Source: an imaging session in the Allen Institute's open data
# Somatostatin cells in visual cortex: quiet on grey, amplified by brief arousals, and driven hardest by a film

For seventy minutes, one inhibitory neuron in this mouse's primary visual cortex did nothing measurable. It ignored a grey screen, bouts of running and 4,651 flashes of natural pictures. Then a film began, and the cell produced 53 calcium transients in five minutes. It was the extreme case among nine somatostatin (Sst) interneurons recorded together. All were nearly silent on a grey screen, and all reached their highest average responses during the film.

The mouse also supplied an experiment of its own. It stopped running about a quarter of the way through the pictures and settled into a rest broken by a brief pupil dilation every seven seconds or so. Flashes that arrived during these small arousals drove the Sst cells about two-thirds more strongly than flashes just before them. In this patch of cortex, the scene largely determined whether Sst cells were recruited, and the animal's state helped set how strongly, second by second.

## The circuit and the experiment

Other work has established the basic wiring. Sst cells in the upper cortical layers pool excitation from surrounding pyramidal neurons and return inhibition, mainly to their dendrites. Their excitatory synapses facilitate: they transmit weakly at first and strengthen with repeated firing. Sst cells therefore respond late and favour sustained, widespread activity. They are themselves inhibited by VIP interneurons, which become active during locomotion (reviewed by Yavorska and Wehr, 2016, Frontiers in Neural Circuits).

The nine cells lay in one plane 275 µm deep, roughly lower layer 2/3, in a four-month-old male mouse from the Allen Institute's Visual Behavior project. They expressed the calcium indicator GCaMP6f and were imaged 31 times a second; cells that were never active would have been missed. The mouse had been trained to report picture changes, but on this day it only watched, without reward. It had seen these eight pictures in just one earlier session.

Five minutes of grey screen preceded an hour of flashes, each lasting 250 ms and followed by 500 ms of grey. Each picture repeated about eleven times before changing, and 157 flashes were omitted. Five more minutes of grey and ten showings of a 30-second film ended the session.

Activity is given as the percentage rise above resting fluorescence, after subtracting the signal from surrounding tissue. The resting level includes much background, so percentages understate activity in dim cells. A trace of screen light reaching the detector confirmed the stimulus timing to about one imaging frame. Ranges in brackets are 95% confidence intervals. All measurements come from this one session.

## 1. A film recruits cells that pictures barely reach

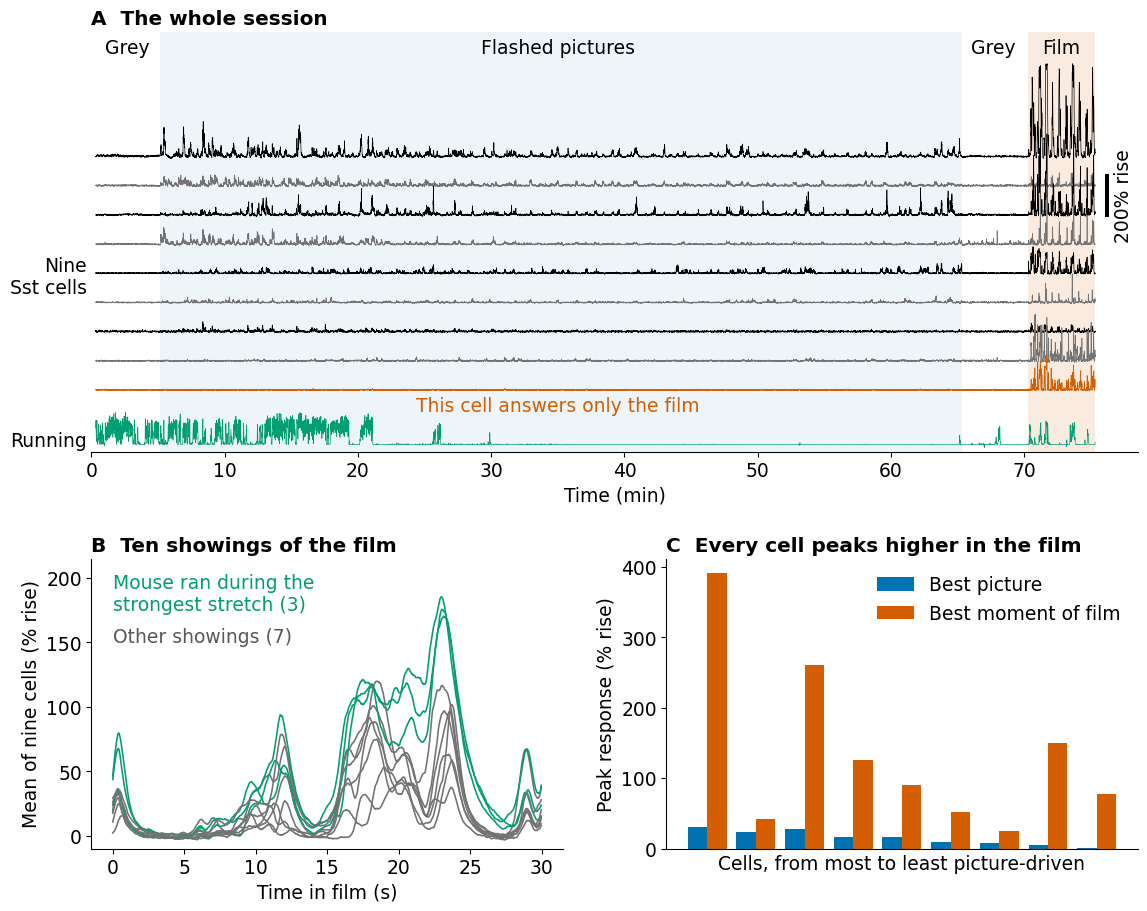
The population averaged a 2.5% rise during the hour of pictures and 28% during the film. The brightest cell supplied over two-fifths of that film signal, but the median cell was also ten times more active in the film. Besides the cell that ignored every picture, a second reached only 5% for its best picture but 151% at its best moment in the film. Judged on pictures alone, both would have been classed as nearly inactive.

The film's drive was concentrated. One nine-second stretch, from 15.5 to 24.5 s, held 70% of the activity, and seven of the nine cells peaked within it. Between 2 and 5.5 s the population was as quiet as on grey. Every cell repeated its time course across showings, with correlations of 0.58 to 0.83, against at most 0.31 when the showings were shifted in time. Different cells also resembled one another, with a mean correlation of 0.50 between their average time courses.

Part of the film's advantage has ordinary causes. The film roused the mouse, and with the animal still and pupil size matched, the advantage fell from elevenfold to between three- and fivefold. The film was also on screen continuously, letting calcium accumulate, whereas pictures filled only a third of the time. Together these could account for much of the average difference. They do not readily explain the two cells that went from almost nothing to strong responses. Nor was the film's advantage uniform: against the last ten minutes of pictures, when the focus was similar, one cell was only about twice as active in it.

A plausible mechanism is that certain scenes keep many pyramidal cells firing for seconds, which suits facilitating synapses far better than a quarter-second flash. Familiarity may contribute. The film routinely closes these sessions while the pictures were nearly new, and Sst activity in layer 4 is known to grow as a stimulus becomes familiar (Hayden and colleagues, 2021, Journal of Neuroscience). This session cannot separate motion, duration and familiarity.

## 2. On a grey screen the cells fall almost silent

The nine cells together produced 1,303 transients during the pictures and 425 during the much shorter film, counting rises above 15%. Six were active as the recording opened, apparently before the screen lit. Once that burst had passed, the first grey period held no transients at all. The mouse was running for two-thirds of that period, so the silence was not drowsiness.

The second grey period held eleven transients. Ten came from a single cell, and the remaining one, in its nearest neighbour, coincided with one of those ten. The shared fluctuations seen during vision had no clear counterpart on grey. The average correlation between cells was 0.47 in the film, 0.20 during pictures and below 0.05 on grey. Neither the end of the pictures nor the end of the film produced a visible rebound.

Calcium imaging can miss sparse or steady firing, so these cells need not have been electrically silent. But apart from the unexplained opening burst, strong, coordinated activity came only with patterned images. This fits a feedback inhibitor that is recruited only when the pyramidal population passes some threshold. It also agrees with reports that Sst cells favour high contrast (Millman and colleagues, 2020, eLife).

## 3. Brief arousals amplify the response for about two seconds

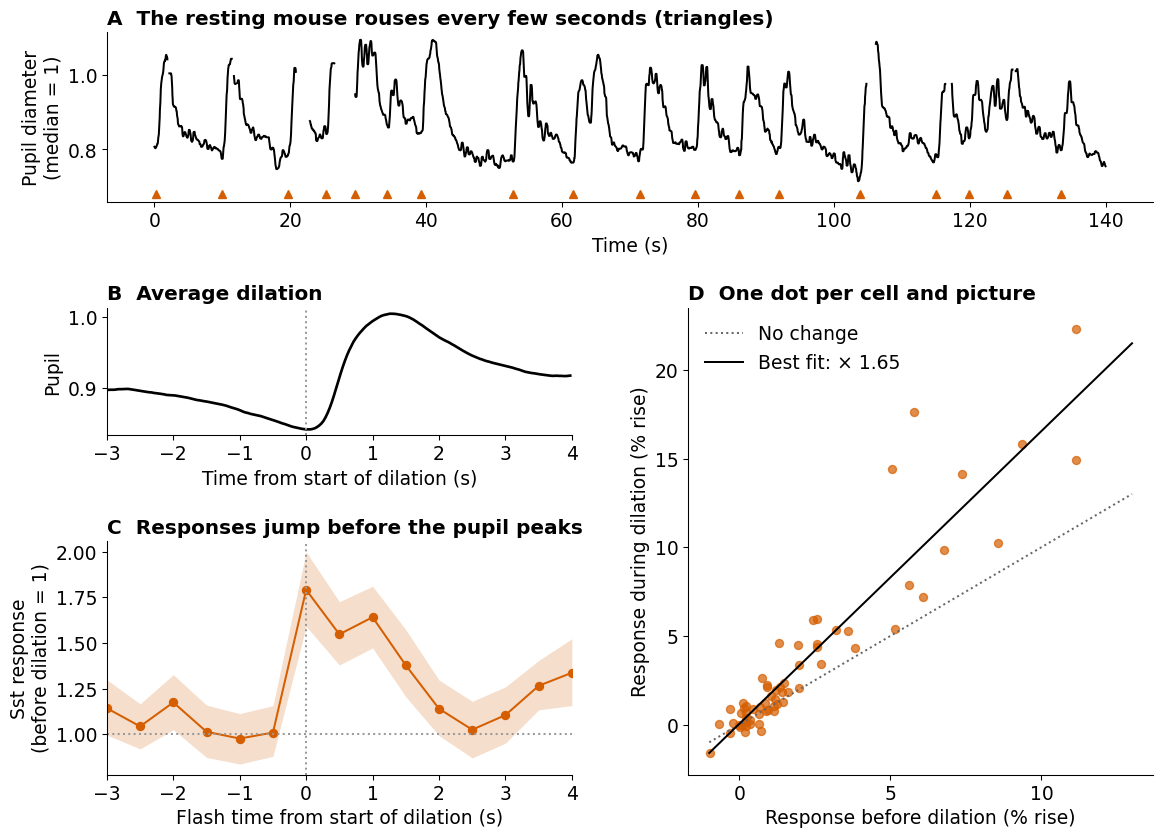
During 43 minutes of almost unbroken rest, the pupil dilated abruptly 313 times, at a median interval of 6.9 s. On average it widened by 19% and peaked after 1.3 s. Picture changes did not trigger these events: 15% of dilations closely followed a change, as expected by chance.

Flashes arriving in a 1.5 s window starting just before a dilation evoked responses 1.66 times (1.52–1.83) those in the preceding 1.5 s, allowing for which picture was shown. Against all other resting flashes the factor was 1.48. A thousand shifts of the dilation times never gave more than 1.16. Seven of the eight picture-driven cells showed the effect individually, with factors from 1.3 to 2.2. Small dilations gave a factor of 1.35 and large ones 1.97. The factor was 2.1 in the first third of the rest, when dilations were largest, and about 1.5 thereafter.

The cells changed before the pupil had opened. Flashes within a quarter of a second of dilation onset already evoked 1.8 times the earlier response, although the pupil was then 3% narrower than before. By 2.5 s the response had returned to its earlier size while the pupil was still wide. Extra light entering the eye therefore cannot explain the boost.

Arousal scaled the calcium response and left picture preferences largely intact. Responses to each cell's two best pictures rose from 5.5% to 9.4%, while responses to its three worst stayed below 0.5%. On grey, 31 similar dilations changed activity by −0.1%, effectively nothing. Because the indicator under-reports weak firing, a small added drive could also look like this scaling.

The boost persisted in the half of events with the least eye movement (1.63) and the least brain movement (1.53). It was much weaker in the surrounding tissue (1.16) and absent from the unresponsive cell. Dilations did tend to come with a tiny twitch of the wheel, so arousal cannot be separated from fidgeting. They also explain little about any single flash: on held-out trials they added about one percentage point to the roughly 24% of response variance explained by picture identity.

The direction of the effect matters. If arousal simply switched on VIP cells, which then silenced Sst cells, these responses should have shrunk. Noradrenergic and cholinergic axons in cortex are known to become active about 1 s and 0.5 s ahead of the pupil (Reimer and colleagues, 2016, Nature Communications), which suits the early onset seen here. A plausible guess is that these modulators strengthen the visual drive from pyramidal cells, or bring Sst cells closer to threshold, by enough to outweigh any added VIP inhibition. Neither the modulators nor the other cell types were recorded.

## 4. Running amplifies vision but does not visibly drive the cells

The mouse ran for 63% of the first 16 minutes of pictures and for 1% of the remainder. Within that early period, responses were 1.40 times larger when it ran than when it paused; shifted running records gave 0.83 to 1.23. In the film, running raised activity 2.3-fold at the same moments of the clip. All nine cells increased, although this estimate rests on a few running bouts, mostly in the showings with the widest pupil (p = 0.002 against reshuffled showings).

On grey, mean activity was 0.5% during running and 0.4% during pauses. The cells were consequently poor reporters of locomotion. Even during the pictures, all nine together distinguished running from pausing with a score of only about 0.6, where 0.5 is chance and 1 is perfect.

The boost agrees with earlier findings that locomotion enhances Sst activity during visual stimulation but not in darkness (Pakan and colleagues, 2016, eLife). The result on grey departs from earlier work, in which running raised the activity of most Sst cells even in front of a grey screen (Dipoppa and colleagues, 2018, Neuron); a modest rise in firing could have escaped detection here. What this session adds is that a passing arousal in a resting mouse gave a boost comparable to that of running. Both may act on the same visually driven loop between pyramidal and Sst cells.

## 5. The second flash of a picture is the strongest

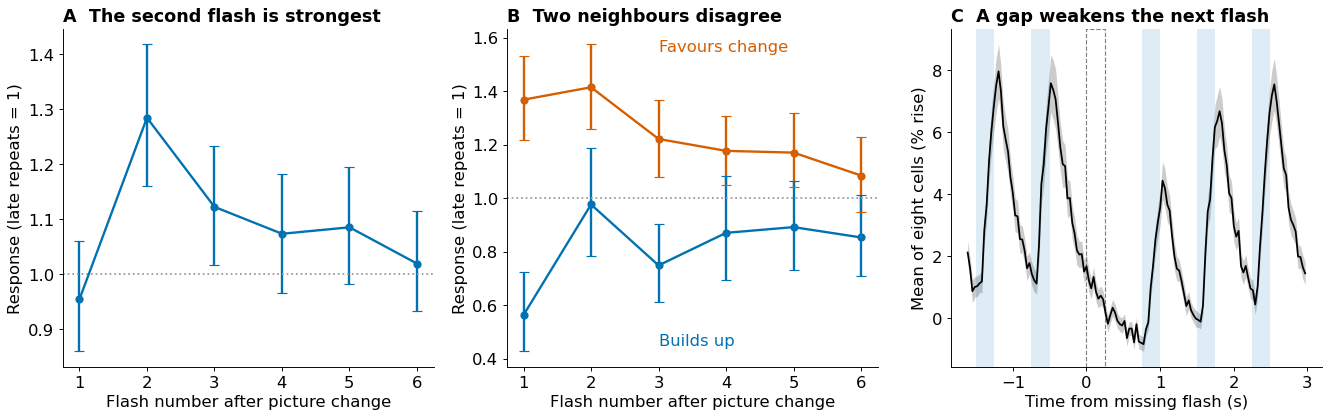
A response to a cell's best picture began 85 to 140 ms after flash onset and peaked near 290 ms. It then decayed, with no separate response to the picture's disappearance.

A cell that simply adapted would respond most to the first flash of a new picture. This population did not. Across 337 changes, the first flash evoked 0.95 times (0.86–1.06) the response to late repeats of the same picture, and the second evoked 1.28 times (1.16–1.41). The second flash exceeded the first by 35% (24–47%), and responses then relaxed over the next few repeats. The advantage held for all eight pictures. It remained at 42% when the mouse was still, and at 32% when no pupil dilation fell near the change.

The average conceals opposite behaviours. One cell answered a change with only 0.56 of its late response and needed a second flash to catch up. Another answered with 1.37 times its late response and adapted after the second flash. The population as a whole hardly marked changes, distinguishing them from repeats with a score of 0.57.

Interrupting the rhythm also weakened the cells. None responded to an omitted flash, consistent with the wider dataset, in which omissions recruit VIP cells and pictures recruit Sst cells (Najafi and colleagues, 2025, iScience). The flash after the gap evoked a rise 17% (4–28%) smaller than the flash before it, despite the longer time to recover, and the next flash restored the response. The session's very first flash gave just 0.6%, and the following four gave 7% to 12%, though that is a single observation.

Two processes probably overlap: a fast priming by recent activity and a slower adaptation to the repeated picture. Priming could come from facilitating synapses, or from the fading of VIP inhibition set off by a change or a gap. Both sensitizing and depressing forms of adaptation have been described among cortical interneurons (Heintz and colleagues, 2022, Nature Communications).

The priming was not wholly specific to the picture. A preferred picture's first flash evoked 1.12 times its late response when the previous picture had also driven the cell, and 0.77 when it had not. Leftover calcium, which makes the indicator more sensitive, could contribute to this and to the weak response after a gap. It does not easily explain why the second flash exceeds later ones.

## 6. The cells share a favourite picture, yet distinguish the others

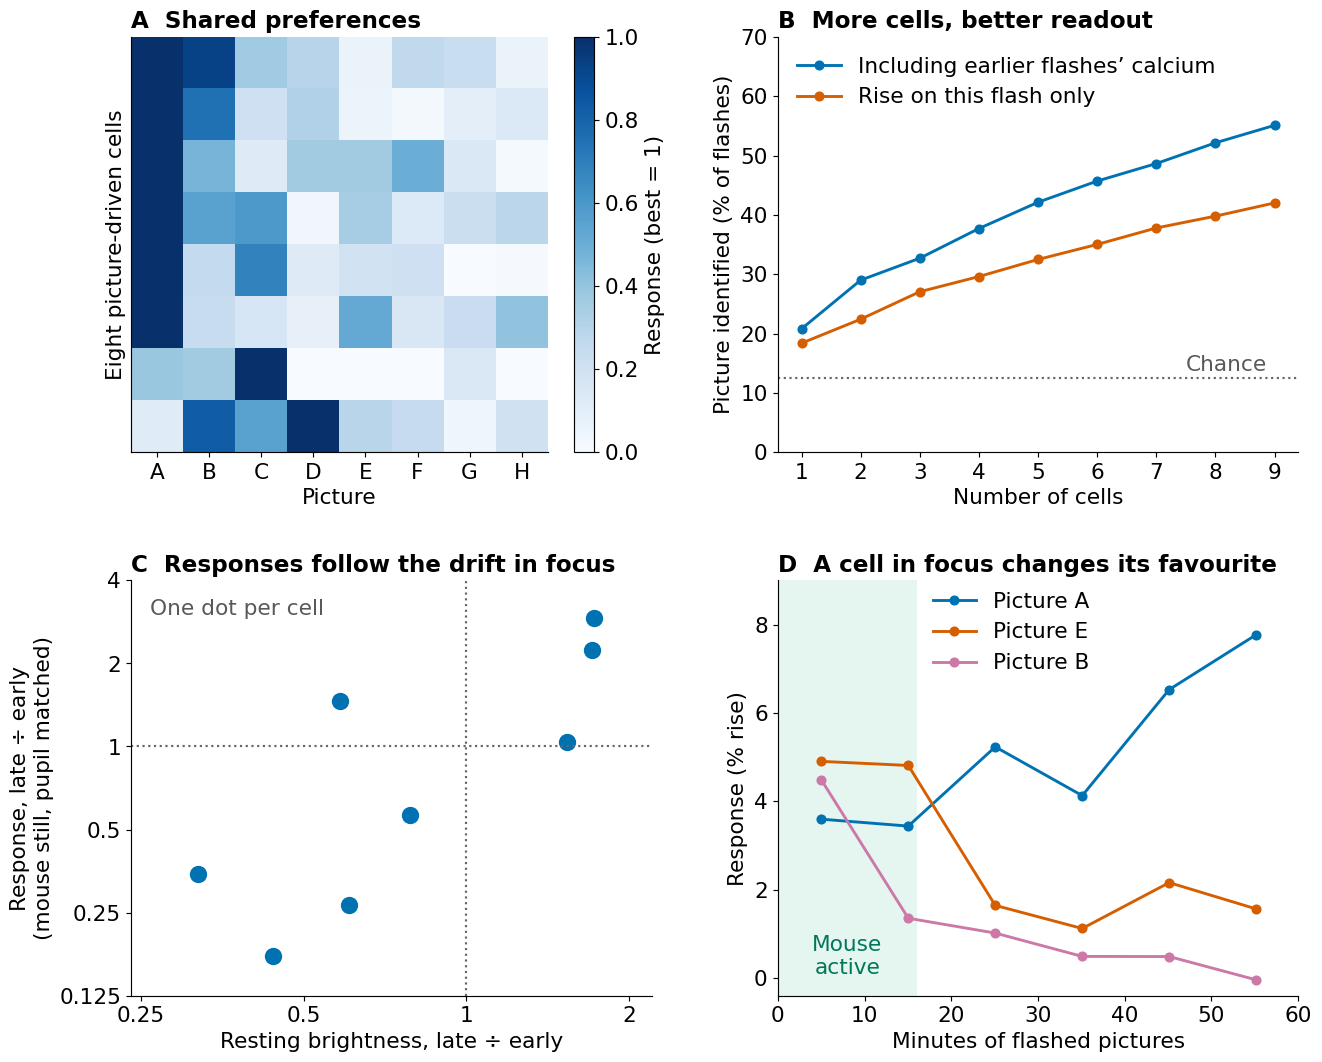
Eight cells responded to pictures, each to between four and eight of them. Over the whole hour six preferred the same one, though one of them only narrowly. The best picture drove the population six times as strongly as the worst. Preferences correlated by 0.44 between cells, more than in any of 5,000 shuffles. Cells with similar preferences also tended to fluctuate together from flash to flash.

The cells were nevertheless far from interchangeable. On held-out flashes, one cell identified the picture 21% of the time on average, against 12.5% by chance. Three cells reached 33%, five 42% and all nine 55%, with no plateau. Some of that came from calcium left by earlier flashes of the same picture; the rise on a single flash gave 42% with all nine. Averaging across one picture's run of repeats raised accuracy to 73%. The mean activity of the nine gave only 23%, so most of the information lay in which cells responded. Arousal made the pattern clearer: in the resting mouse, accuracy rose from 54% just before a dilation to 63% during it.

Pooling from overlapping sets of pyramidal cells would explain the shared favourite, and a different weighting of those inputs in each Sst cell would explain the rest. If their output follows their calcium, different scenes recruit different patterns of dendritic inhibition.

## 7. Responses changed as the mouse settled and the focus drifted

Responses in the last 34 minutes of pictures were only 38% of those in the first 16. Much of this tracked state: comparing only still periods with similar pupil size, the figure was about 73%. Even then, three cells had fallen to about a third or less of their early response, while three others had grown.

These differences between cells probably owe much to the microscope. Measured above the surrounding tissue, resting brightness changed by −68% to +72%, as expected if some cells slid out of the focal plane and others into it. The three fading cells had lost about 40 to 70% of their brightness. Across the eight picture-driven cells, the change in brightness correlated with the change in response at 0.8.

Preferences shifted too, which focus explains less easily. In one cell that stayed in focus, three pictures evoked 3.5%, 5.3% and 3.6% early on, but 6.1%, 1.6% and 0.3% later. Across the population, a readout learned in the early period identified 62% of held-out early flashes but only about 33% of later ones, even allowing for each cell's overall change in strength. A readout learned mid-session still achieved 56% at the end.

This could be picture-specific habituation to a nearly new set, but the evidence does not establish that. The eye settled into a different position around the time running stopped, moving the pictures across the receptive fields, and that alone could produce such selective losses. The effects of brief arousals and of repetition compare flashes only seconds apart, so such slow changes cannot account for them.

## What the session suggests

These Sst cells behaved as a feedback brake with a high threshold might, although the calcium indicator adds a threshold of its own. A grey screen barely engaged them, even in a running mouse. Brief pictures engaged them modestly and selectively, a second flash did so better, and a few seconds of film engaged them strongly. Arousal increased whatever response the scene produced. One interpretation, untested here, is that dendritic inhibition rises in step with excitation each time the animal rouses, keeping the more responsive cortex in check. Recording pyramidal, VIP and Sst cells together through these brief arousals would test it.

